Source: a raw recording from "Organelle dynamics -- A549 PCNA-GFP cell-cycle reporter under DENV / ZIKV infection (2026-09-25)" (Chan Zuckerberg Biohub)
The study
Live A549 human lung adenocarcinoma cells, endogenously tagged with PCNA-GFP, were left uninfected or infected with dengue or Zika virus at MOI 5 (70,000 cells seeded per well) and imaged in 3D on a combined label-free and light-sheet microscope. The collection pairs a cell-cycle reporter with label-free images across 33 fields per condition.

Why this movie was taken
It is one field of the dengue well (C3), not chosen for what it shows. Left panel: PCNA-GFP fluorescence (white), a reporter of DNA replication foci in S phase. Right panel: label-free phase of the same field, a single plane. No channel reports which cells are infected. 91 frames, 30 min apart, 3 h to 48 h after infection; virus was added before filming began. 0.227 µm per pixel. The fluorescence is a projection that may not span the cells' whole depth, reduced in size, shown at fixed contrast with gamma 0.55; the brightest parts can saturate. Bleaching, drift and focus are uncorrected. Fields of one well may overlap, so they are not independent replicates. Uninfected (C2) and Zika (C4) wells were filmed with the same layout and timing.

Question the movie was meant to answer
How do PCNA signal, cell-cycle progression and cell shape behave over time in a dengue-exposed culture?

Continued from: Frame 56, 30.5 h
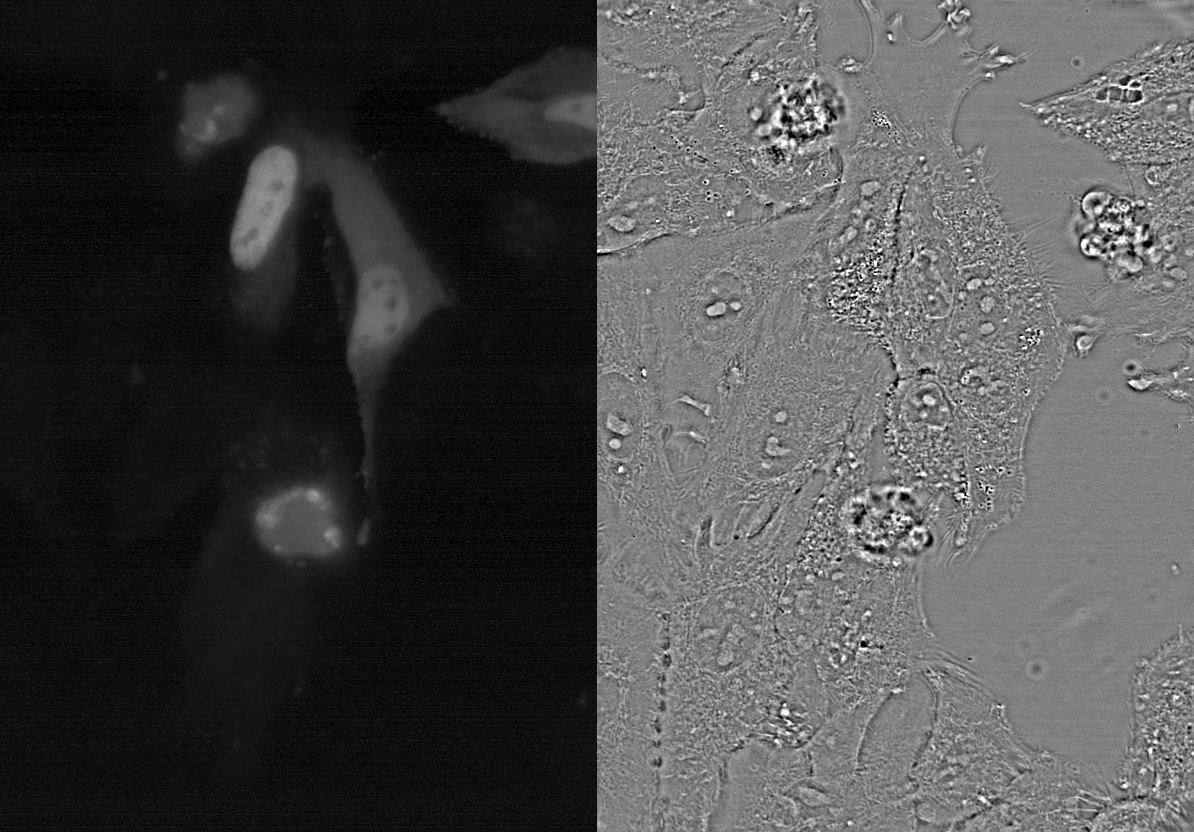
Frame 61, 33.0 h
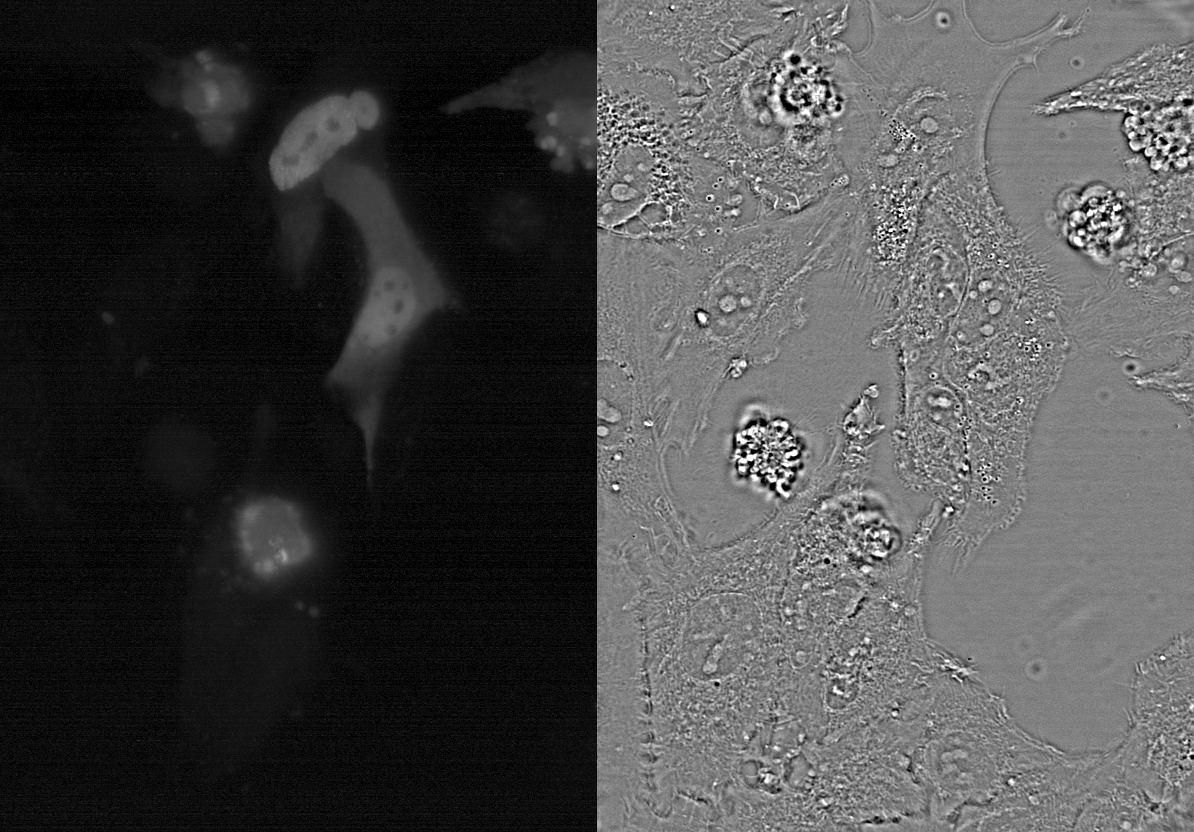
Two more cells die abruptly, each within about 30 min and with features of apoptosis. A PCNA-dark cell left of the lowest corpse is still flat with clear nucleoli at 32.0 h; by 32.5 h it is a ball of blebs on retraction fibres, and its former footprint is bare. The marginal daughter, already vacuolated at 30.5 h, keeps its shape through 32.5 h, then by 33.0 h its body breaks into PCNA-bearing blebs while its tapering process stays attached. That is about 11.5 h after its mother's furrow. Caspase-driven actomyosin contraction probably causes both collapses. At the lower border another PCNA-dark cell draws up on retraction fibres at 32.5 h and is flat again by 33.0 h, probably dividing. Deaths accumulate, but without an infection marker dengue cannot be assigned as the cause in any one cell.

The uppermost nucleus grows a round lobe at one end by 32.0 h, with a second bulge by 33.0 h. PCNA remains concentrated there, suggesting a herniation or lobulation of a still-sealed envelope. From 31.0 h its nuclear PCNA dims, by about a third at 33.0 h, more than its neighbour's, so some PCNA may be lost or degraded. The cell stays in apparent G2, about 4.5 h after losing its puncta. The surviving sister shortens its trailing process, still without foci 20 h after furrowing.

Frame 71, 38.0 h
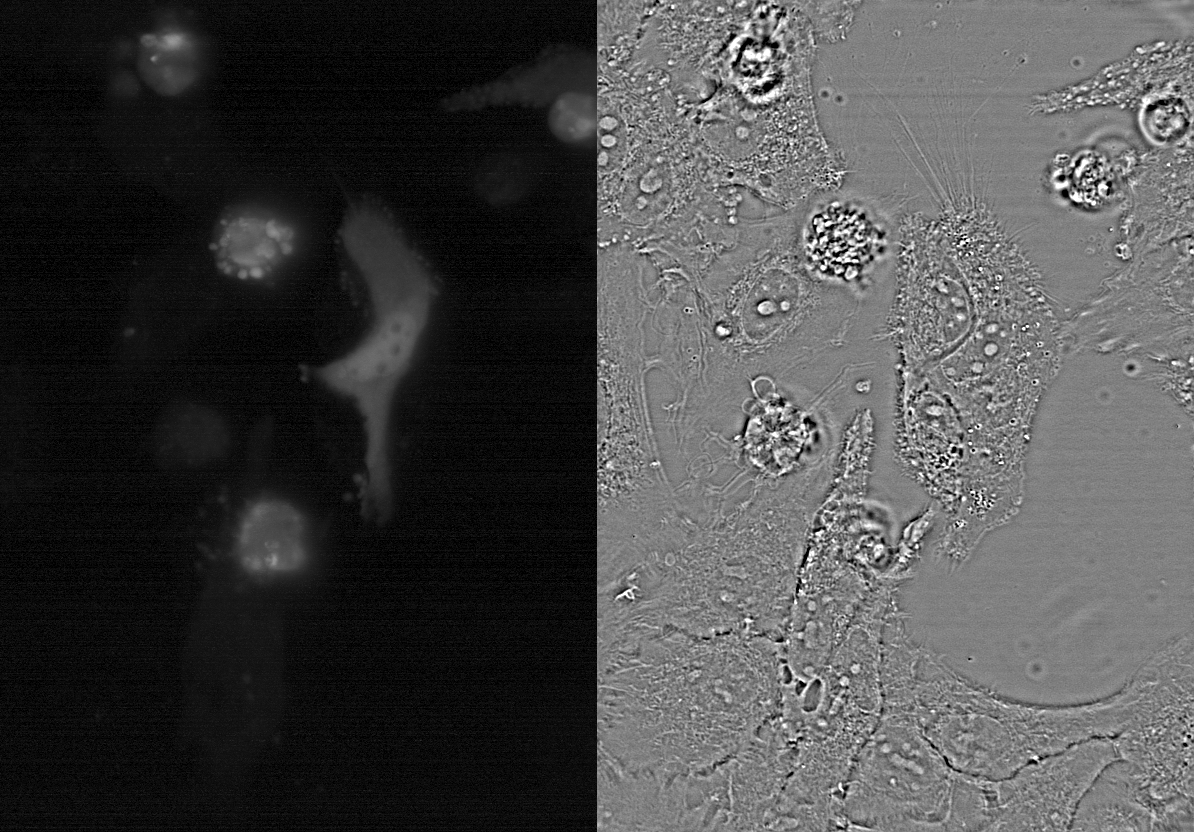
The uppermost cell dies in apparent G2, at least 8.5 h after its PCNA puncta cleared and without entering mitosis. Before that, its nuclear lobe flattens back against the nucleus, and by 36.5 h a PCNA-rich sliver lies apart from it, probably a sealed fragment pinched off or joined by a strand too thin to see. Nuclear PCNA has by then fallen to about half its 31.0 h level, but nucleoli are intact at 37.0 h. By 37.5 h the cell has collapsed around a shrunken, brightened nucleus; by 38.0 h it is a ball of PCNA-bearing blebs and its territory is bare, as expected of apoptosis. Like the lowest cell, it dies after a long G2-like wait, so unresolved replication stress or DNA damage is possible, though the trigger is unknown.

Mitosis continues nearby. A large PCNA-dark cell is rounded on retraction fibres with a metaphase plate at 35.5 h; by 36.0 h a cleft splits it into two daughters, flat by 36.5 h. Another cell rounds at the upper edge at 36.0 h.

The surviving sister stays without foci 25 h after furrowing. Arrest in G1 or quiescence is possible, but an uninfected sister pair also stayed without foci for at least 24 h. By 38.0 h its upper end retracts and its nucleus bends. The marginal daughter's blebs condense into a rounded corpse, while the PCNA-dark corpse swells thin-walled blisters, probably secondary necrosis.

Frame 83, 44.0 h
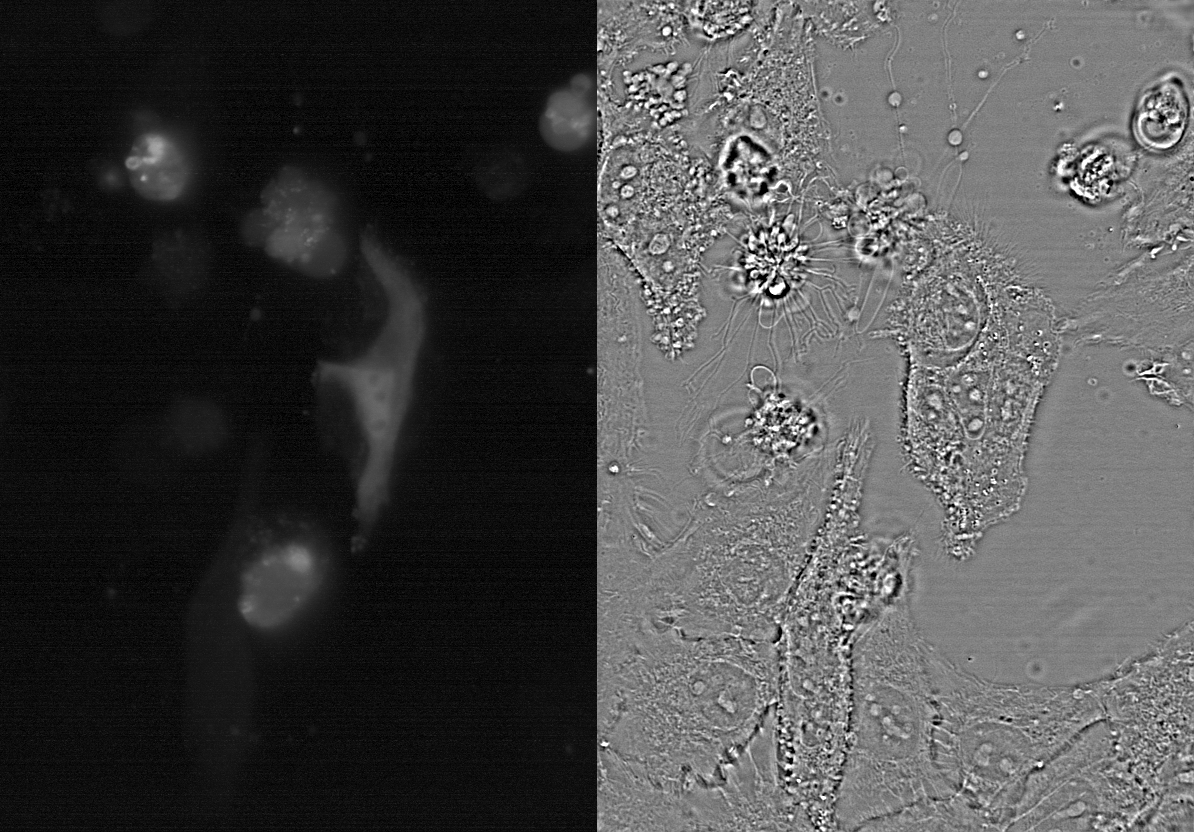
Cell death spreads to more PCNA-dark cells while the last nearby tagged cell holds its long G1-like state. At the upper edge of the sheet, a cell becomes a mass of blebs by 41.5 h and a rounded corpse by 42.5 h. The flat cell between the two blebbing corpses still has clear nucleoli at 42.5 h; by 43.0 h it is a ball of blebs, and by 44.0 h retraction fibres radiate over its bare footprint. Both resemble apoptosis, though caspase activity and infection remain unmeasured. The granular cell at the left edge carries clustered blebs along its margin by 44.0 h but keeps clear nucleoli. I see no clear division.

The uppermost cell's corpse moves against the surviving sister by 40.0 h, perhaps pulled by residual adhesions. From 41.0 h its PCNA dims as its blebs swell and merge, so its membrane is probably failing in secondary necrosis. The older PCNA-dark corpse inflates a broad, thin-walled blister, as expected of the same process.

The surviving sister keeps smooth nuclear PCNA and distinct nucleoli, without foci 31 h after furrowing, so a lasting G1-like arrest is likely. Endogenous PCNA falls when non-transformed cells leave the cycle, though not in HeLa cells (PMC5464964), so its largely kept PCNA neither proves nor excludes quiescence. It narrows, but remains attached.

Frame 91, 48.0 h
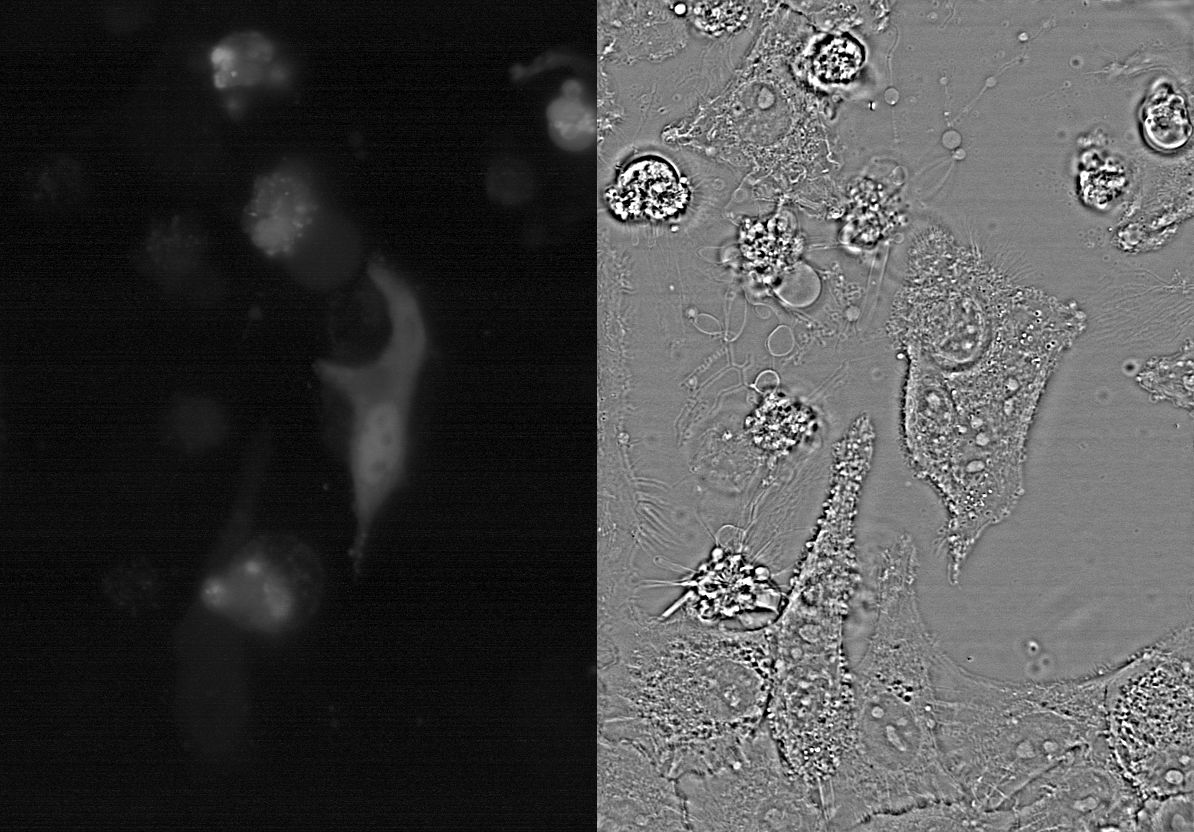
Cell death keeps spreading at the end of filming, and I see no clear division. The granular, PCNA-dark cell at the left edge is flat at 44.5 h but rounded by 45.5 h. Another, below the older corpse, is still spread at 47.0 h and by 47.5 h is a ball of blebs on retraction fibres. Abrupt actomyosin contraction in apoptosis would explain both.

Earlier corpses progress toward probable secondary necrosis. The cell that balled up by 43.0 h inflates a clear blister from about 46.5 h, while the older dark corpse's blister loses its sharp outline by 48.0 h, perhaps by rupture. The uppermost cell's corpse swells a blister with dilute PCNA but keeps punctate remnants in its body, so soluble and retained PCNA probably separate.

The surviving sister remains without foci 35 h after furrowing, its nucleoli intact and its lower end tapering: a durable G1-like state, arrested or quiescent. About nine rounded corpses now dot this field, against one in three uninfected fields at the same hour. That points to infection of the culture as a contributor, but which cells carry dengue stays unknown.

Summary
PCNA reports replication by its arrangement: loaded on active forks it forms foci, and unloaded it spreads through the nucleoplasm. Early on, the A549 cells cycled. The uppermost tagged cell left S phase by 5.5 h and furrowed at 7.0 h. The central cell cleared its last foci by 11.5 h, reached metaphase at 12.5 h and furrowed at 13.0 h. A marginal cell left S by 19.5 h and divided by 21.5 h. PCNA-dark neighbours also divided.

Other cells stalled. The lowest cell finished S at 8.5 h, then stayed in apparent G2 until it died from 20.0 h. The uppermost daughter entered S at 12.5 h, faded to faint mottling from 18.0 h, cleared its puncta by 28.5 h and died by 37.5 h without mitosis. One central daughter died at 20.0–21.5 h, while her sister stayed G1-like to 48 h. From 20.0 h, deaths with apoptotic features accumulated among tagged and dark cells, thinning the sheet. Several corpses later swelled, probably through secondary necrosis.

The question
The movie answers partly. It shows PCNA behaviour and shape clearly for a few cells: focal S phase (3.0, 18.0 h), smooth G2 (12.0 h), mitosis (12.5–13.0 h), and blebbing collapse (20.0–21.5, 33.0, 37.5–38.0 h). Division did not stop after the first day: cells rounded at 29.0 and 32.5 h, and one passed from metaphase to two daughters at 35.5–36.0 h. I saw no clear division after that as deaths mounted. PCNA showed no single pattern before death: cells died from apparent G1 and G2. Smooth PCNA alone cannot separate those stages, so staging relies on each cell's history.

Uninfected fields filmed in parallel give a scale. At 48 h three of them held one corpse in total and were still dividing, while this field held about nine, a second dengue field at least five, and a Zika field about nine. Death on this scale therefore goes with virus exposure, but it is one well per condition, fields may overlap, and infection is unmarked, so no single death or arrest can be assigned to dengue. The cell-cycle timings differ less: uninfected cells took about 13–17 h in S phase and 2–7 h in G2, and one sister pair stayed without foci for at least 24 h.

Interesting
1. *S phase without a late pattern, then no mitosis.* The uppermost daughter's 15.5–16 h of S-like texture is not long, but its foci were strongest at the start, nearly vanished at 18–25 h and cleared without the coarse late foci seen in every other S phase followed to its end, infected well or not. It then waited at least 8.5 h and died. The lowest cell, after a normal late S, waited about 11.5 h and died. Incomplete replication or a checkpoint is possible; I am confident of the pattern and timing, not the cause, with two cells. Test with EdU pulses, γH2AX, a cyclin B1 reporter, and ATR or WEE1 inhibition in matched uninfected fields.

2. *Divergent sisters.* One central daughter died about 7 h after furrowing; the other lacked foci for 35 h, with nuclear lobes, a small separate PCNA-rich body and persistent cytoplasmic PCNA. Arrest is likely, a segregation error speculative; a long focus-free state and cytoplasmic PCNA also occur in uninfected cells. Test with p21 and CDK2 reporters, a chromatin marker and single-cell viral RNA.

3. *Nuclear lobing and PCNA loss before death.* The uppermost nucleus grew lobes from 32.0 h, lost about half its PCNA signal between 31.0 and 36.0 h while the neighbouring sister's fell by only about a fifth, and apparently shed a PCNA-rich fragment by 36.5 h, before collapse. Lobed nuclei also occur in an uninfected field whose cells keep dividing, so lobing alone does not predict death. Lamina weakness, PCNA degradation or early caspase activity could explain the combination. Test with lamin B1, an import reporter and live caspase-3 imaging.

